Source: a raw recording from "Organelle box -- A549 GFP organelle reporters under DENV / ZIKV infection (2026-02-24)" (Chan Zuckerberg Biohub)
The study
Live A549 human lung adenocarcinoma cells, each well carrying one GFP-tagged organelle marker, were imaged in 3D every 6 h on a spinning-disk confocal, either uninfected (two wells) or with Dengue or Zika virus. The collection lets organelle markers be compared across these conditions over time.

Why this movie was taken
It is one of nine Zika-condition fields (well D4) with this marker; nobody chose it for what it shows. Left, grey: GFP-tagged ATG101, a marker for autophagosome formation sites, as a maximum projection that may not span the whole cell depth; shown at gamma 0.7, so grey level is not proportional to intensity, and the brightest parts can saturate. Right, grey: label-free phase of the same field, one plane. Only 4 frames, at 0, 6, 12 and 18 h after the first; filming began a few hours after virus was added, exact delay and dose not given. 0.352 µm per pixel. No channel reports which cells are infected. Cells can move, divide or detach unseen between frames. Bleaching, drift and focus are uncorrected. Fields of one well may overlap and are not independent replicates.

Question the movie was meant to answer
Over 18 h in a Zika-exposed well, do the ATG101 signal and the cells' number, shape or phase texture change, and if so, how and in which cells?

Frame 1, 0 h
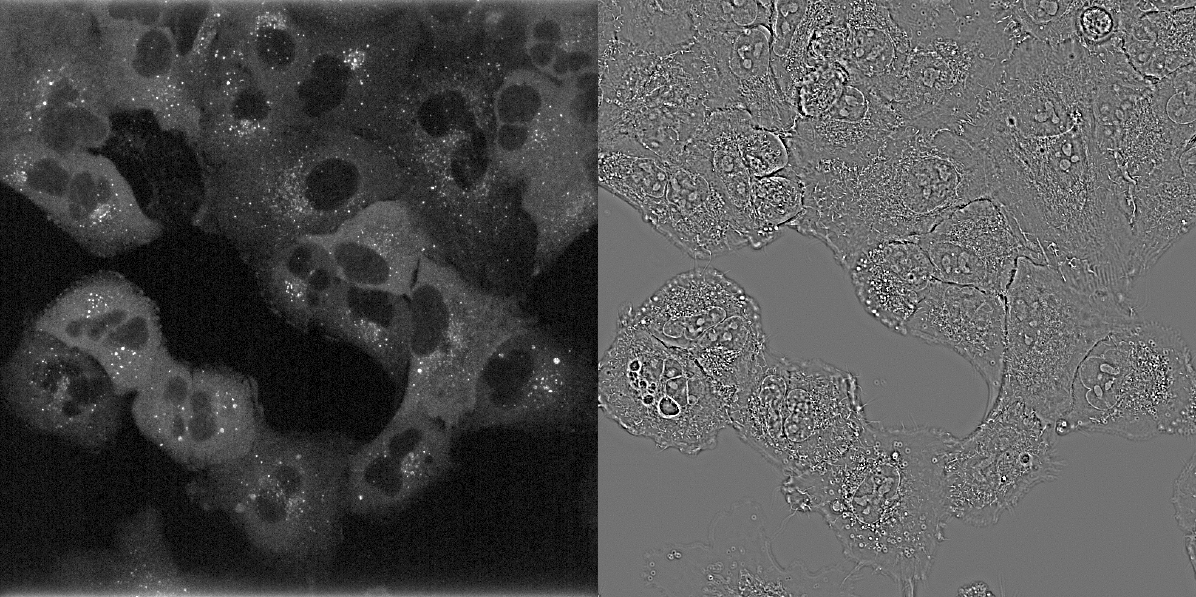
These A549 lung epithelial cells keep a standing autophagy-initiation machinery. ATG101 stabilises its HORMA-domain partner ATG13 within the ULK1-FIP200 complex, which waits in the cytosol. From other work, starvation or organelle stress gathers the complex into puncta on ER-associated membranes, where phagophores begin and from which it leaves as they mature. Zika replicates on remodelled ER, and its NS2B-NS3 protease can block ER-phagy by cleaving FAM134B [PMC6971992], so the experiment asks whether this balance shifts over 18 h.

At this first time point, already a few hours after virus addition, most ATG101 is diffuse in the cytoplasm and largely excluded from nuclei. Nearly every cell also holds puncta, often clustered beside the nucleus, consistent with basal initiation; the largest could instead be aggregates or autofluorescent lysosomes. Diffuse level varies between neighbours, probably reflecting expression and cell thickness; at the sheet edge a few domed cells are nearly dark, so they probably express little reporter. The cells form spread, joined sheets around open substrate. Many nuclei are lobed or paired, and in the island two pairs sit back to back with their puncta on opposite sides, as recently divided daughters would, so pairing need not mean multinucleation.

One cell at the island edge contains phase-distinct vacuoles, the largest about 7 µm and free of ATG101, beside a nucleus in several lobes. One small rounded, granular body lies on the sheet, probably a dying cell. Zika can vacuolate cells by swelling ER [PMC6971992], but a lone early example may be unrelated stress, and infection is not reported here.

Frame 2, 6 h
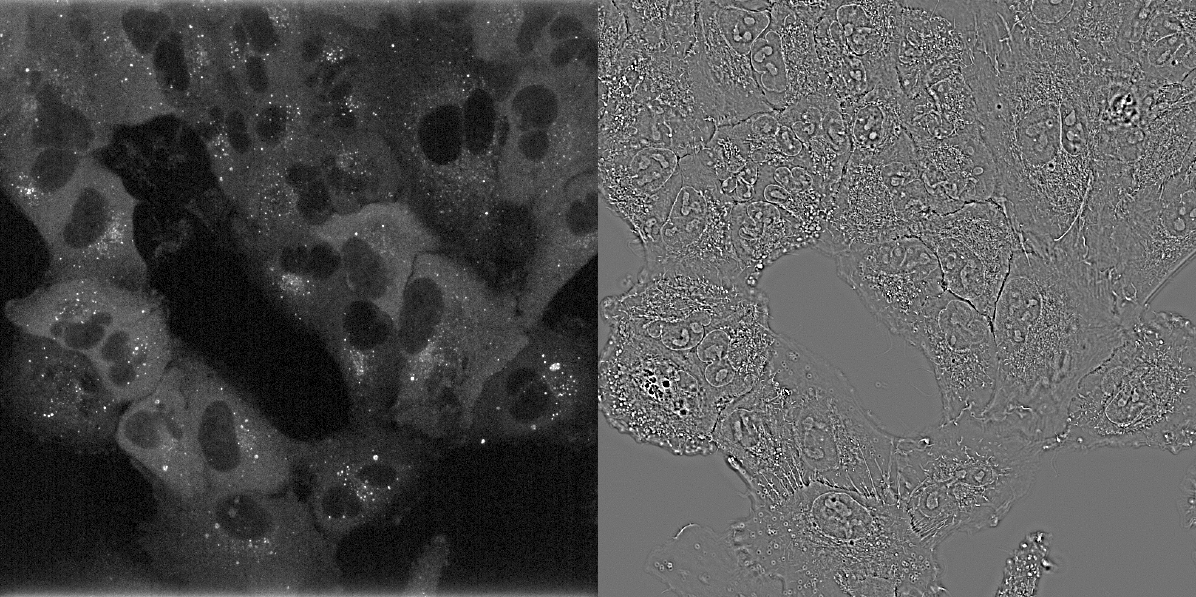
The cells are still spreading, joining and probably dividing, while autophagy initiation stays close to its earlier basal pattern. In the upper sheet a cell that had one large round nucleus is replaced, in the same footprint, by two smaller lobed nuclei back to back, each with its ATG101 cluster on the far side; it probably divided between frames and re-formed a juxtanuclear initiation zone in each daughter. In the island, one close pair of nuclei has separated into two cells stretched along the gap. The edge of the upper sheet has advanced to meet the island, and the nearly dark domed cells have flattened, expanding their patch from about 770 to 1,380 µm². The gap is now fully enclosed and shrinks from about 2,800 to 2,100 µm². Such crawling and spreading need intact actin and adhesion, so most cells show no obvious cytopathic effect.

ATG101 remains mainly cytosolic, with puncta in most cells at a similar or slightly lower density. A cell beside the gap has a finer, denser perinuclear cluster, but with 6 h between frames it could be new or rearranged.

The vacuolated cell stays attached, but its largest vacuole has given way to compartments of about 3 µm. The large ATG101-free hole has gone from the projection too, so focus may not be the whole explanation; emptying or fission could contribute. Vacuolation is not advancing steadily so far, and infection remains unknown.

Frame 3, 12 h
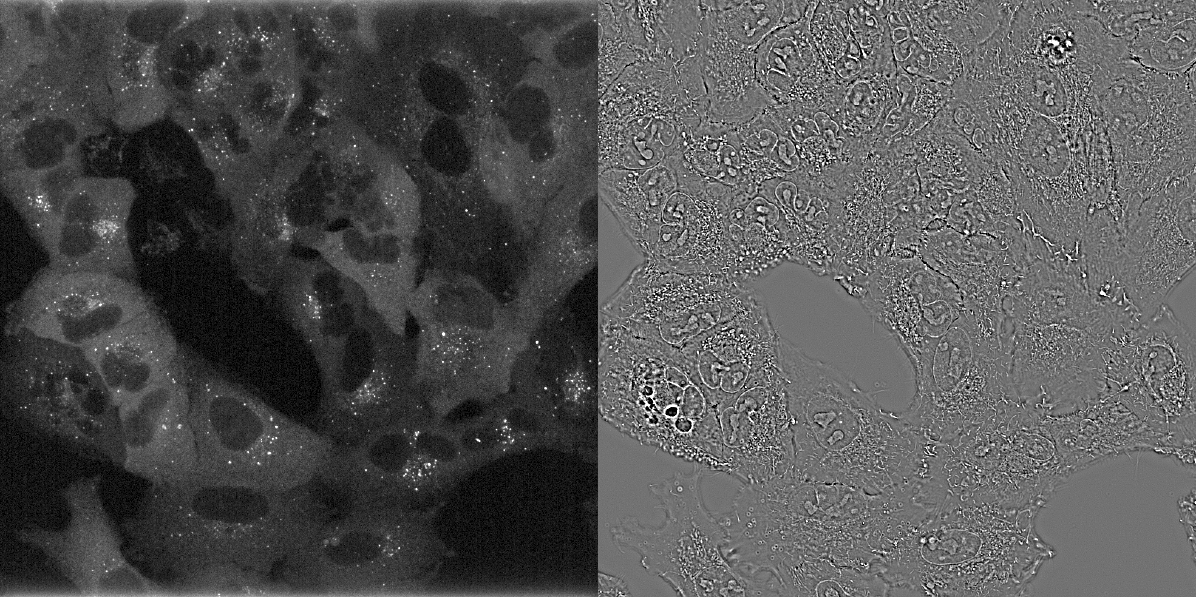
Autophagy initiation redistributes within a few cells without rising across the field. In the island cell with the large nucleus, ATG101 that was partly a fine haze at 6 h is now discrete, bright puncta, perhaps because more ULK1 complex is assembling on ER or because complexes linger when phagophores mature slowly. The cluster in a neighbour above the island is brighter than at 6 h but only about as strong as at 0 h, and another beside the gap is little changed. Puncta per area of cell stay steady, so these look like fluctuations of single cells. Focus, crowding, nutrient depletion or Zika could each contribute.

The sheet remains motile: cells have narrowed the gap by about a third, to roughly 1,400 µm², and joined along its lower side, while a spread cell with brighter reporter now occupies the lower margin, probably having crawled in.

The vacuolated cell again contains large, phase-distinct vacuoles that exclude ATG101, two of them about 5–6 µm, close to their size at 0 h. They may have enlarged again or returned to the imaged plane; either way vacuolation fluctuates or persists rather than resolving. Its lobed nucleus is still visible beside them, and it holds about as many puncta as before. Several upper cells show clustered, ATG101-poor lobes that phase mostly outlines as nuclear lobes containing nucleoli. Widespread cell loss is not visible.

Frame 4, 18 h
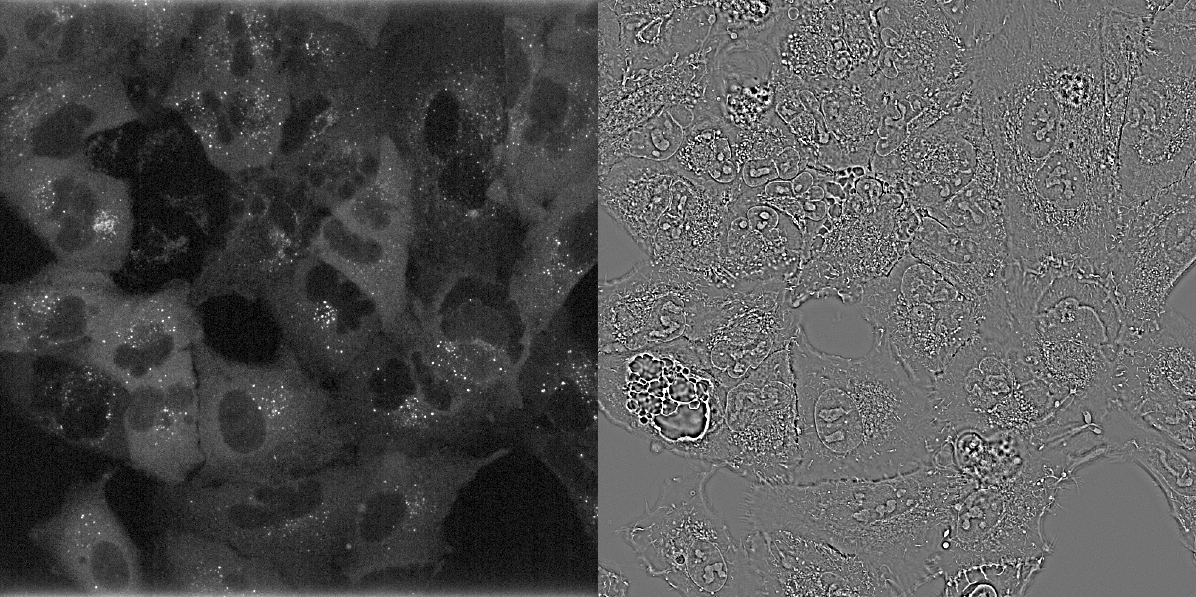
Vacuolation surges in one cell while the sheet goes on closing. The island cell's vacuoles, at most about 6 µm wide at 12 h, are now a crowded mass some 30 µm across with one compartment of about 20 by 16 µm, probably through swelling and fusion. They displace the cytosol, so its diffuse ATG101 is squeezed to the rim and its nucleus is no longer recognisable in phase. Its puncta line the mass but are no more numerous than before, so vacuolation is not accompanied by obvious extra initiation. In the upper sheet, a cell has acquired ATG101-poor compartments with sharp phase borders packed around its nuclear lobes, possibly new vacuoles, though some could be clefts along the cell border. Rounded, granular bodies on the sheet have risen from one to at least four, probably dying cells or debris.

This fits emerging Zika cytopathy. Crowding alone is a weaker explanation, because three uninfected fields that filled in as much showed no comparable vacuole mass or rise in coarse phase texture, but one Zika well cannot settle the cause.

Cells from the upper sheet, including the nearly dark ones, have crawled down and joined the lower island, shrinking the gap to an oval of about 390 µm², so most retain working adhesion and actin-driven spreading. Juxtanuclear ATG101 clusters persist beside it, one now more compact, while other cells keep scattered puncta. Puncta per area of cell are unchanged, so differences remain between cells rather than field-wide.

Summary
A549 cells hold most ATG101 in the cytosol, as part of the ULK1 complex, and from other work recruit it transiently to ER-associated sites where phagophores form. Throughout 0–18 h the marker stayed mainly diffuse and excluded from nuclei, with puncta in most cells, consistent with continuing basal initiation. Puncta density was about 30 per 1,000 µm² of cell at 0 h and 25–26 afterwards. Single clusters fluctuated: one above the island dimmed at 6 h and recovered by 12 h, and one island cell gained brighter puncta. Puncta seen every 6 h show neither initiation rate nor autophagic flux.

Meanwhile the cells spread, joined and probably divided: by 6 h one large nucleus in the upper sheet was replaced by two, with ATG101 clusters on opposite sides. The central gap shrank from about 2,800 to 2,100, 1,400 and 390 µm², so adhesion and motility persisted. One island cell followed another course: vacuoles of up to 7 µm at 0 h looked smaller at 6 h, were large again at 12 h, and formed a crowded mass about 30 µm across at 18 h. Rounded, granular bodies rose from one to at least four at 18 h.

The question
The movie answers this partly. ATG101 shows no field-wide change, and puncta density also stays nearly level in three uninfected fields. Cells cover more substrate by 18 h (about 73% to 86%), as uninfected cells also do; migration across the field edge prevents a reliable count of division or death. Shape changes mostly reflect spreading and crowding. Phase texture changes most, and late: the area of coarse, sharp texture roughly doubles between 12 and 18 h, in the vacuolated cell, an upper-sheet cell and the rounded bodies, and more mildly elsewhere. Two other fields of this well show a similar rise and the three uninfected fields do not, so a Zika effect is plausible. With one Zika well, no infection marker and uncorrected focus, it cannot be assigned to particular cells or proved.

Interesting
1. The island cell stays attached, with vacuoles that exclude ATG101 and no matching rise in puncta. In other Zika-infected cells, ER-derived vacuoles precede paraptosis-like death [PMC6971992]; endosomal swelling is an alternative. The final enlargement is clear; its origin is unknown. ER and LAMP1 markers with Zika envelope staining and faster imaging would test it.

2. Several nuclei are lobed or paired, and at 18 h one ATG101 cluster lies in the concavity of an indented nucleus. Zika builds perinuclear replication factories [PMC5915449], but similar nuclei are present at 0 h and in uninfected fields, and some pairs here become separate cells. My confidence in a viral link is low. DNA, lamin and dsRNA staining would separate these.

3. Very dim cells in the upper sheet roughly double their area, from about 770 to 1,520 µm², mostly by 6 h as domed cells flatten into the gap. Low reporter expression is likely. Tracking with a nuclear dye and staining endogenous ATG101 would test this.

